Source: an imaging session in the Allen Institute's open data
# Inhibitory neurons in visual cortex hold a motionless pattern for as long as it stays

One inhibitory neuron in this mouse's primary visual cortex behaved like a switch. It came on when a particular striped pattern appeared, stayed on for the 52 seconds that the pattern once remained, and went off when it was replaced. Nothing on the screen moved in that time. The same stripes turned upside down barely affected the cell.

This cell was the extreme case of something general. Responses to an unchanging image are usually expected to fade, and inhibitory neurons are usually expected to be broadly tuned. Here three quarters of them kept a lasting preference among four stationary patterns, and two thirds of those preferred the same one. Brief bursts rode on top of that steady activity. Some came from changes on the screen. Others, at least as large, came when the mouse was about to lick, and similar ones continued after it had stopped licking.

## The circuit and the task

Inhibitory interneurons control when and how strongly the excitatory cells around them fire. Other work divides them into families. Parvalbumin cells give fast inhibition near the cell body, somatostatin cells inhibit dendrites, and VIP cells mainly inhibit other interneurons. Neurogliaform cells, common near the surface, give slow and diffuse inhibition. In this mouse, a female of nearly six months, all families were targeted with the calcium indicator jGCaMP8s. They cannot be told apart here, so every assignment to a family below is a guess.

The account rests on 460 cell bodies with clear signals, imaged together for an hour at seven depths beneath a patch of cortex 400 µm wide. An eighth, shallower plane was too dim to use. The 206 "upper" cells lay 81–156 µm down, around the top of layer 2/3. The 254 "deep" cells lay 220–343 µm down, reaching towards layer 4. Activity is given in SD, the standard deviation of each cell's own signal over the hour.

The mouse was in the first stage of learning to report visual changes. Head-fixed on a running disc, it watched a stationary grating that switched between horizontal and vertical 283 times, with no blank in between. Each grating lasted a median of 9.4 seconds. A lick within a second of the switch earned water, and premature licks postponed the next switch. Twelve switches came with free water and are left out of the mouse's scores.

Each orientation came in two versions, called A and B here, labelled as 180° rotations of each other. Such a rotation leaves the orientation of stationary stripes intact and can only move the bright and dark bars. The images themselves were not available, so both the bar shift and the names "horizontal" and "vertical" are inferred from the labels.

## Interneurons keep reporting a grating that does not move

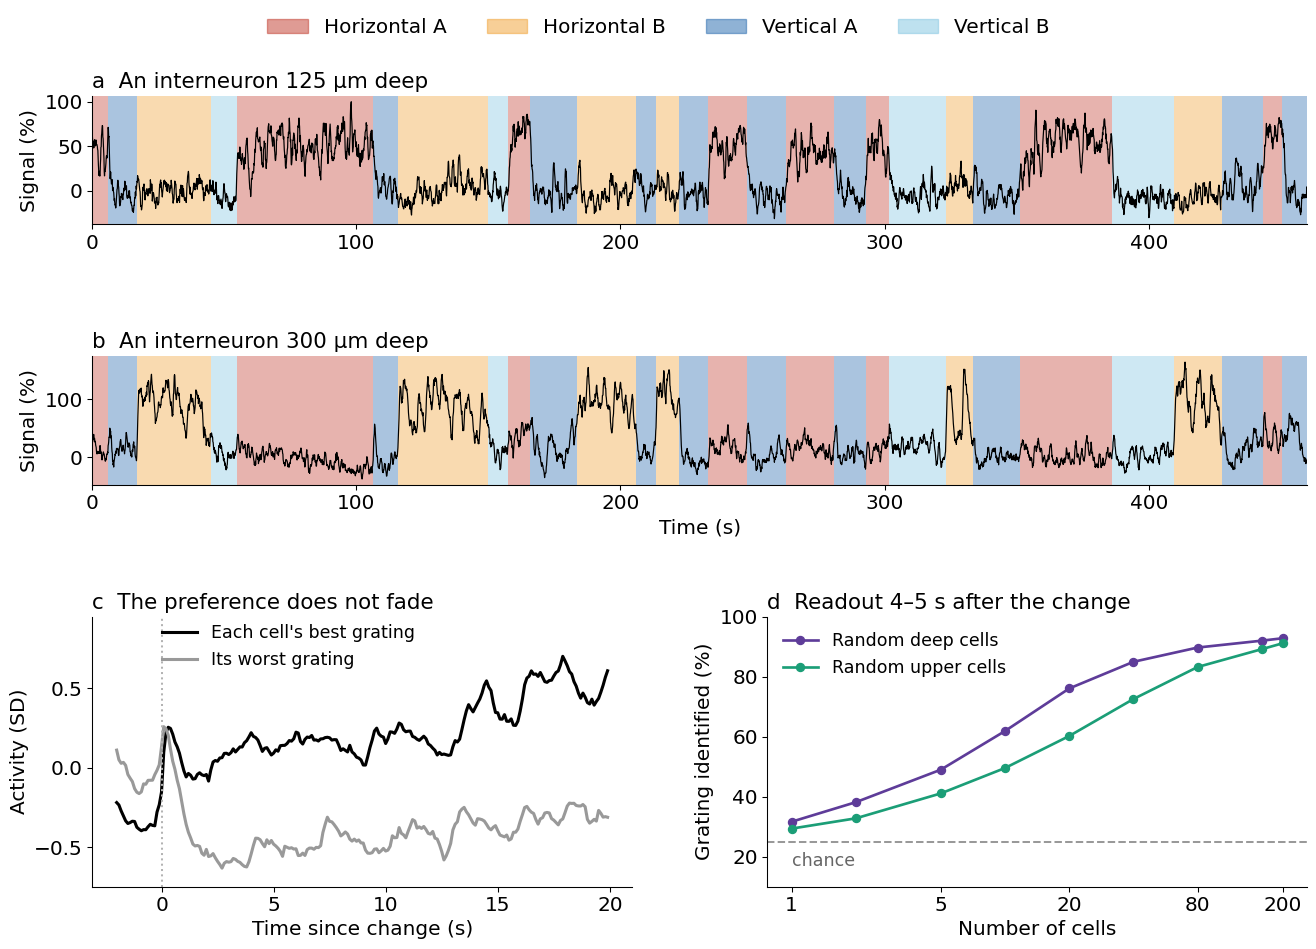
Three to six seconds after a change, the activity of 343 of the 460 cells (75%) still depended on which grating was present, after allowing for running, licking, reward and slow drift. About 1% would do so by chance. Including the faint cells and those at the edge of the image gave 70%.

The preference did not wear off. Across the 34 presentations that lasted more than 20 seconds, the gap between a selective cell's best and worst grating averaged 0.66 SD at 3–6 seconds and 0.81 SD at 15–20 seconds (panel c). It held equally well when the mouse did not run.

Most cells were only mildly selective, but their small preferences added up (panel d). One second of activity from the whole population, taken four seconds after the change, identified the grating on 94% of held-out trials, where guessing gives 25%. Accuracy was still 89% after 20–30 seconds. Ten random cells gave 58%, forty gave 82%, and five well-chosen cells gave 83%. Running, licking and reward alone stayed near chance.

The two most selective cells were nearly binary (panels a and b). The one described at the start, 125 µm deep, brightened by about 50% during horizontal A and by 6% or less during anything else. By itself it told whether that grating was present on 275 of 283 trials. A cell 300 µm deep did the same for horizontal B on 266 trials.

The likeliest source is continuing visual input, since the pattern of activity changed whenever the screen did. Sustained signals from the retina could supply it. So could small eye movements that keep refreshing the edges of the bars. No eye recordings were available, so a motionless screen need not mean a motionless retinal image.

## One arrangement of bars dominates the whole patch

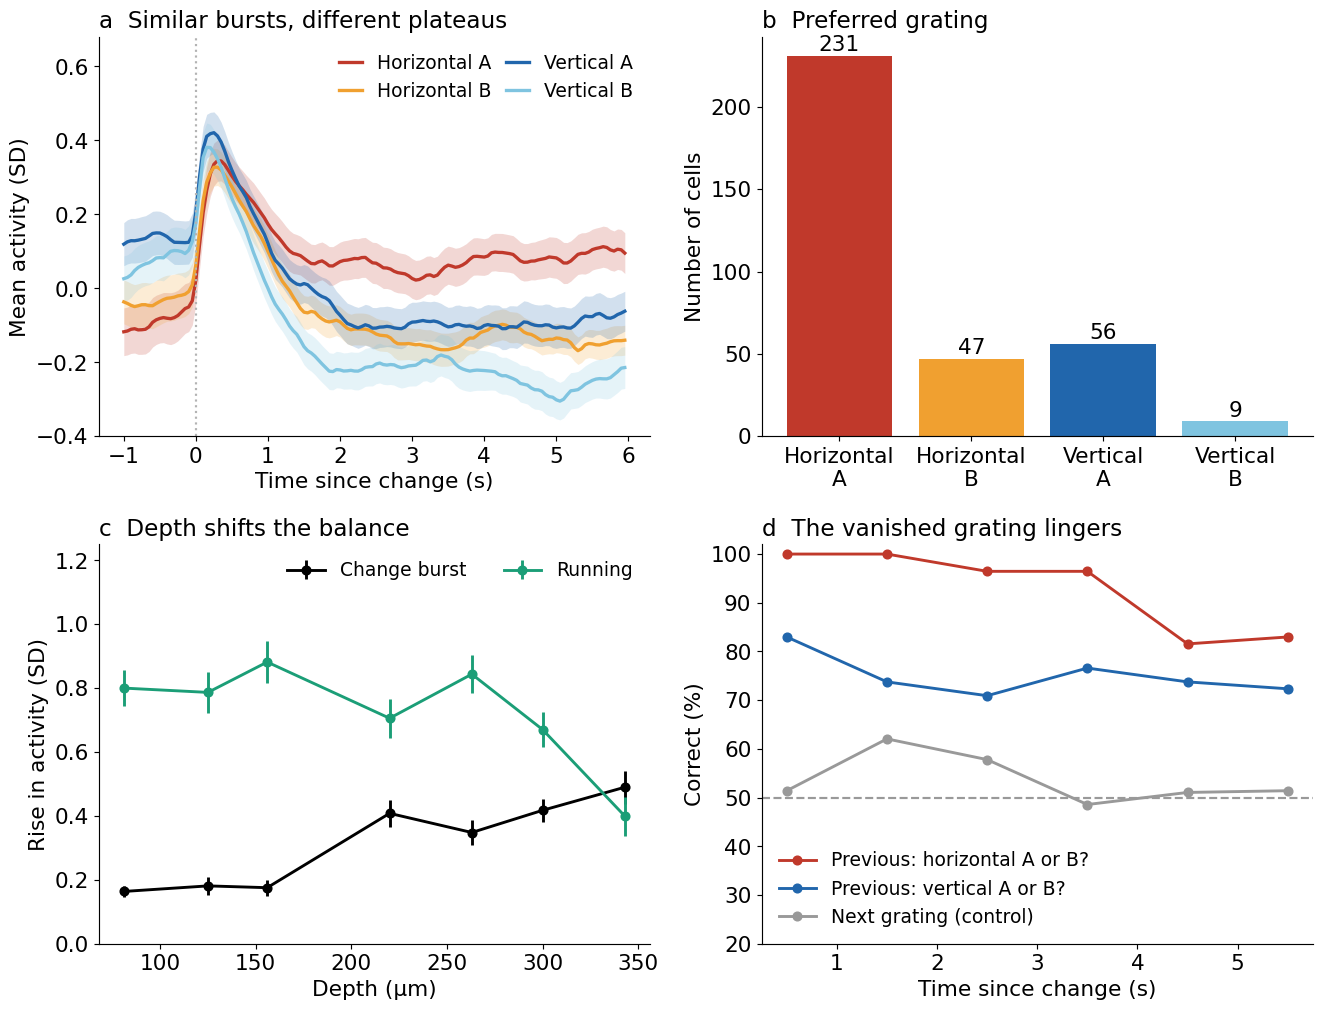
All four gratings drove the population to a similar initial peak, but the plateaus that followed were unequal (panel a; shading shows standard errors). Of the 343 selective cells, 231 preferred horizontal A. Only 47 preferred horizontal B, while 56 and 9 preferred the two vertical gratings (panel b). The imbalance was therefore about more than orientation. The two horizontal gratings were distinguished by 266 cells, and 225 of them favoured A. The average advantage of A over B was 0.25 SD in the first half hour, 0.23 SD in the second, and 0.25 SD on trials without running or licking.

The surrounding mesh of inhibitory axons and dendrites, the neuropil, favoured A as well, and its light can leak into a cell's signal. Subtracting all of it still left 203 cells favouring A and 53 favouring B. A harsher test, which discards everything a cell shares with its surroundings, left 221 selective cells divided about evenly. The cells thus appear to combine a bias common to the patch with preferences of their own.

A plausible cause is the map of visual space. In the published version of this task each bar is 12.5° wide (eLife 2020, PMC7043888), so a small patch of cortex may look mostly at one bar or one edge. Mouse visual cortex also contains domains that favour light or dark (Nature Communications 2022, PMC9072422). Interneurons that pool their neighbours' output would inherit whichever bias prevails locally. Preferences did shift across the patch, but only slightly: position explained 3% of their variation for the horizontal pair and 9% for the vertical pair.

The favoured grating may simply be the one that suppresses these cells least. With the mouse at rest, cells preferring A averaged +0.18 SD during it and −0.23 to −0.33 SD during the others. In the short, presumably blank periods before and after the task they sat at +0.01 and +0.23 SD, close to their level during A. Two such periods make this only a hint.

The circuit's mistakes were lopsided too. The population never confused the two horizontal gratings in 141 trials. All 17 of its errors were between the two vertical ones. Head-fixed mice are known to move their eyes mainly sideways, by 10–20° (Current Biology 2020, PMC7284311). That would shift vertical stripes by about one bar and leave horizontal stripes unchanged on the retina. The explanation is untested here, and the two vertical gratings may simply look more alike to this patch.

## Deep cells give more weight to the screen

A change of grating set off a burst in 351 cells (76%) and a dip in 17. The average burst reached half its height within one imaging frame, about a tenth of a second, peaked near 0.3 seconds and had fallen by half at 0.75 seconds. It mainly announced that something had happened: 87% of the excited cells rose on average for all four gratings.

The burst averaged 0.41 SD in deep cells and 0.17 SD in upper cells (panel c above). Deep cells also held the grating more firmly. It explained a median 11% of the trial-to-trial variation in their plateau, against 5% in upper cells. Twenty deep cells identified it on 76% of trials and twenty upper cells on 60%.

Running raised the activity of 383 cells (83%) and lowered that of 18. Such a rise is a standard result for several interneuron families (eLife 2016, PMC5030095). Twenty random cells distinguished running from rest with 92% accuracy. The effect was about 0.7–0.8 SD at every depth down to 300 µm and fell to 0.4 SD only in the deepest plane. The cells also moved together slowly. Their shared fluctuations took 6–10 seconds to lose half their self-similarity in the upper planes and 5–7 seconds at 220–263 µm, compared with under two seconds at 300 µm and below.

These differences may reflect a changing mix of families, with more fast, visually driven parvalbumin cells at depth and more state-driven VIP and neurogliaform cells above. Other work shows that an interneuron's molecular type predicts how it follows brain state (Nature 2022, PMC9279161). Optics may contribute, because the upper planes were dimmer and the burst steps up exactly where the two imaging beams divide the depths. The difference in burst size did persist among cells of matched signal quality, and after full subtraction of the neuropil.

## A vanished grating leaves a trace

When a horizontal grating was replaced, the pattern of activity that distinguished A from B fell by half in 0.75 seconds and by nine tenths in 2.6 seconds. Yet the population had not returned to a neutral state. Five to six seconds into the new grating, it still revealed which horizontal version had come before on 83% of trials, and which vertical version on 72% (panel d above). Chance is 50%, and mismatched trial labels never exceeded 64%. Activity at that delay could not predict the next grating (51%), which argues against slow drift.

The first seconds of this trace could be nothing more than calcium clearing from the cells. The later part is harder to explain that way, because it no longer resembled the old pattern. After horizontal gratings that pattern had gone by five seconds. At 7–10 seconds it was slightly reversed, at about a tenth of its original size in 46 trials without running, a tentative estimate. Vertical gratings left no such reversal. Instead the population as a whole was about 0.2 SD more active at 5–6 seconds after vertical A than after vertical B.

Adaptation is a reasonable guess at the cause, as in a negative afterimage. Inputs that had been working for many seconds would respond less to whatever followed. This could happen anywhere from the retina onward, and nothing here shows that the mouse used it as a memory.

## Bursts precede dry licks, and continue when licking stops

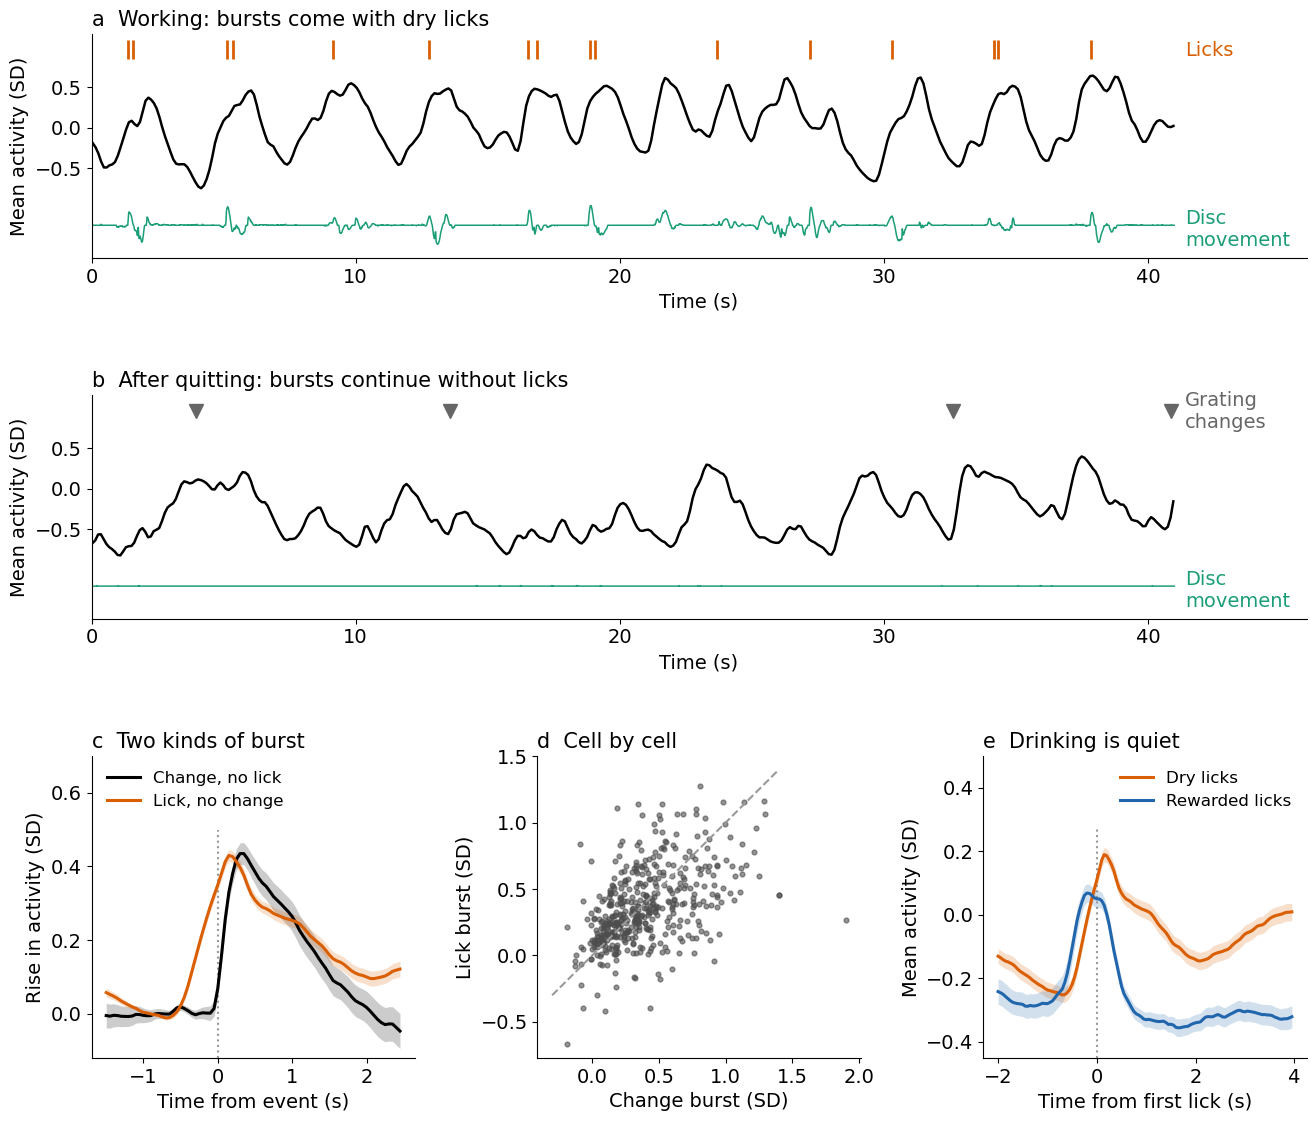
While it was working, the mouse often tested the spout with a few dry licks, typically after pauses of three to five seconds. The inhibitory population rose and fell with these attempts, so that it could appear to oscillate in front of an unchanging screen (panel a).

Across 254 such bouts, begun from rest and well away from any change, 404 cells (88%) became more active and 15 less. The average rise was 0.39 SD, and it too was larger in deep cells. A change of grating that the mouse sat through without moving produced 0.40 SD (panel c). Those changes came mostly late in the session, and changes met at rest during the working period gave 0.30 SD. The lick burst began about 0.4 seconds before the tongue touched the spout, and slightly before the twitch of the running disc that accompanied each attempt.

The two bursts recruited overlapping cells in different proportions. Their sizes correlated at 0.48 across cells (panel d), although each was itself highly repeatable. The population pattern distinguished a change from a dry lick on about 98% of held-out events. Total inhibitory activity is therefore ambiguous about whether the world changed or the animal stirred, but the identity of the active cells resolves it.

Licking can shift the brain under the microscope, but such shifts should brighten some cells and dim others, whereas this effect was overwhelmingly positive. It remained in 78% of cells after full subtraction of the neuropil. Sideways eye movements sweeping across the bars should give larger bursts on vertical stripes, yet the bursts were equal on vertical and horizontal ones (0.40 and 0.39 SD).

The bursts did not need a lick, however. Twenty-three fidgets without one came with a similar rise of about 0.4 SD. More surprisingly, the population kept bursting after the mouse gave up the task (panel b). At rest and between changes, it burst about 12 times a minute during work and 11 times a minute afterwards, with the same average height of 0.46 SD from trough to peak. None of the 106 late bursts came with a lick, and in 70% the disc stayed still.

The likeliest source is a recurring surge of arousal, which launches a lick when the mouse is motivated. In other work, the cholinergic and noradrenergic axons of the cortex follow brief pupil dilations even in mice that are not running (Frontiers in Neural Circuits 2018, PMC5854659). Feedback about unseen movements, such as whisking, could also supply it.

## Drinking leaves most interneurons quiet

If tongue movements themselves drove the cells, drinking should drive them hardest. It did not (panel e above). From 0.8 to 2.5 seconds after a rewarded lick, the mouse was licking 3.6 times a second, against 0.3 after a dry attempt. Even so, 270 cells (59%) were less active than after dry attempts, allowing for the grating, movement and prior activity. The average difference was 0.18 SD.

Thirty cells went the other way, and 19 of them lay in the two deepest planes. Six of the thirty belonged to the small group of 18 cells that running suppressed. They may be a distinct type that is active during quiet consumption, although small movements of the tissue are harder to exclude for so few cells.

Reward is known to activate most VIP cells across the cortex during early learning of an auditory task (eLife 2022, PMC9683790). No such broad activation appeared in this mixed population, though a VIP minority could be hidden within it. Nor is it certain that reward actively suppressed the cells. Activity fell only 0.10 SD below its level before the change, and it fell by a similar 0.07 SD on the 14 comparable unrewarded changes from the working period. The safe conclusion is that sustained licking does little to drive most of these interneurons.

## Missed changes still reach the circuit

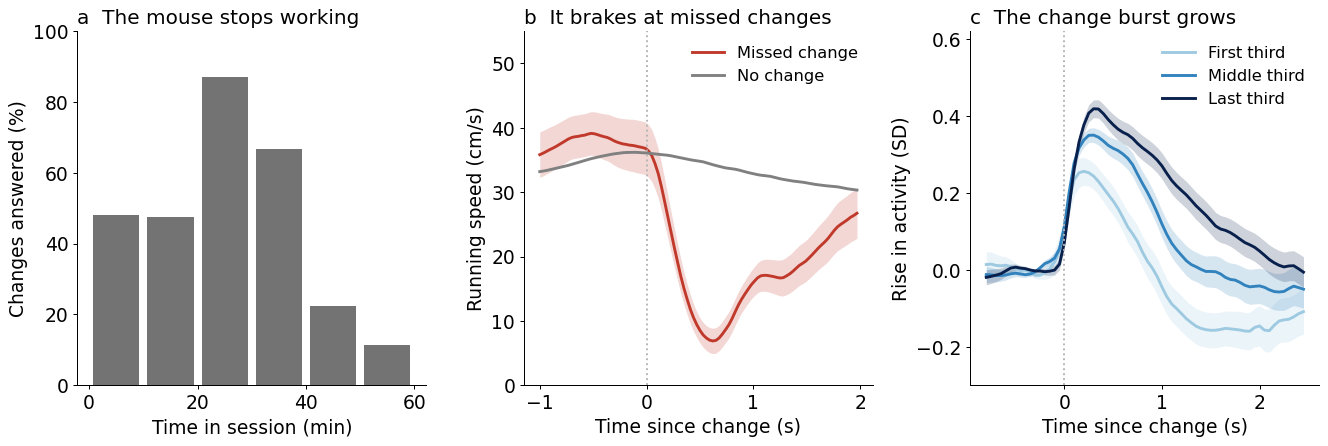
For about 43 minutes the mouse worked, answering 104 of 164 changes with a median delay near 0.6 seconds. When at rest it answered 82%, at least twice the 30–40% expected from its habit of spontaneous licking. When running it answered only 31%. It then largely stopped, answering 12 of the last 107 changes (panel a), probably because it had drunk enough. It received 1.2 millilitres over the session.

Many of the running misses were evidently seen. They still set off a burst of about 0.2 SD. On 32 of 43, the mouse cut its speed by more than half within a second, something it did at only 14% of comparable moments without a change. Median speed fell from 32 to 7 centimetres per second (panel b shows the means). At this stage of learning the change could interrupt running without producing a timely lick.

High inhibitory activity before a change did predict a miss, but running accounted for this. Among changes met at rest, the prediction was no better than chance.

Giving up did not weaken the visual signal either. With the mouse at rest, the change burst grew from 0.23 SD in the first third of the session to 0.33 in the middle and 0.39 in the last (panel c). The held grating could be identified about 91% of the time while the mouse worked and 96% afterwards. The growth began before the mouse quit, so one session cannot separate motivation from the passage of time. A guess is that visual input stands out more as restless movement subsides. In either case, the mouse did not stop for lack of a visual signal in these cells.

## What this suggests

In this one mouse, the activity of inhibitory neurons had a steady part set by the pattern on the screen, a brief part marking visual changes and internal surges that often led into a lick, and a slow part following running. The steady part is the surprise, and it is easy to miss with briefly flashed images. If these calcium signals reflect inhibitory output, the excitatory cells of this patch met each new grating under a level of inhibition partly set by the previous one. Such a standing signal could discount what is already present and make a replacement stand out. That function remains a conjecture, because neither the excitatory cells nor the inhibition they received was recorded.

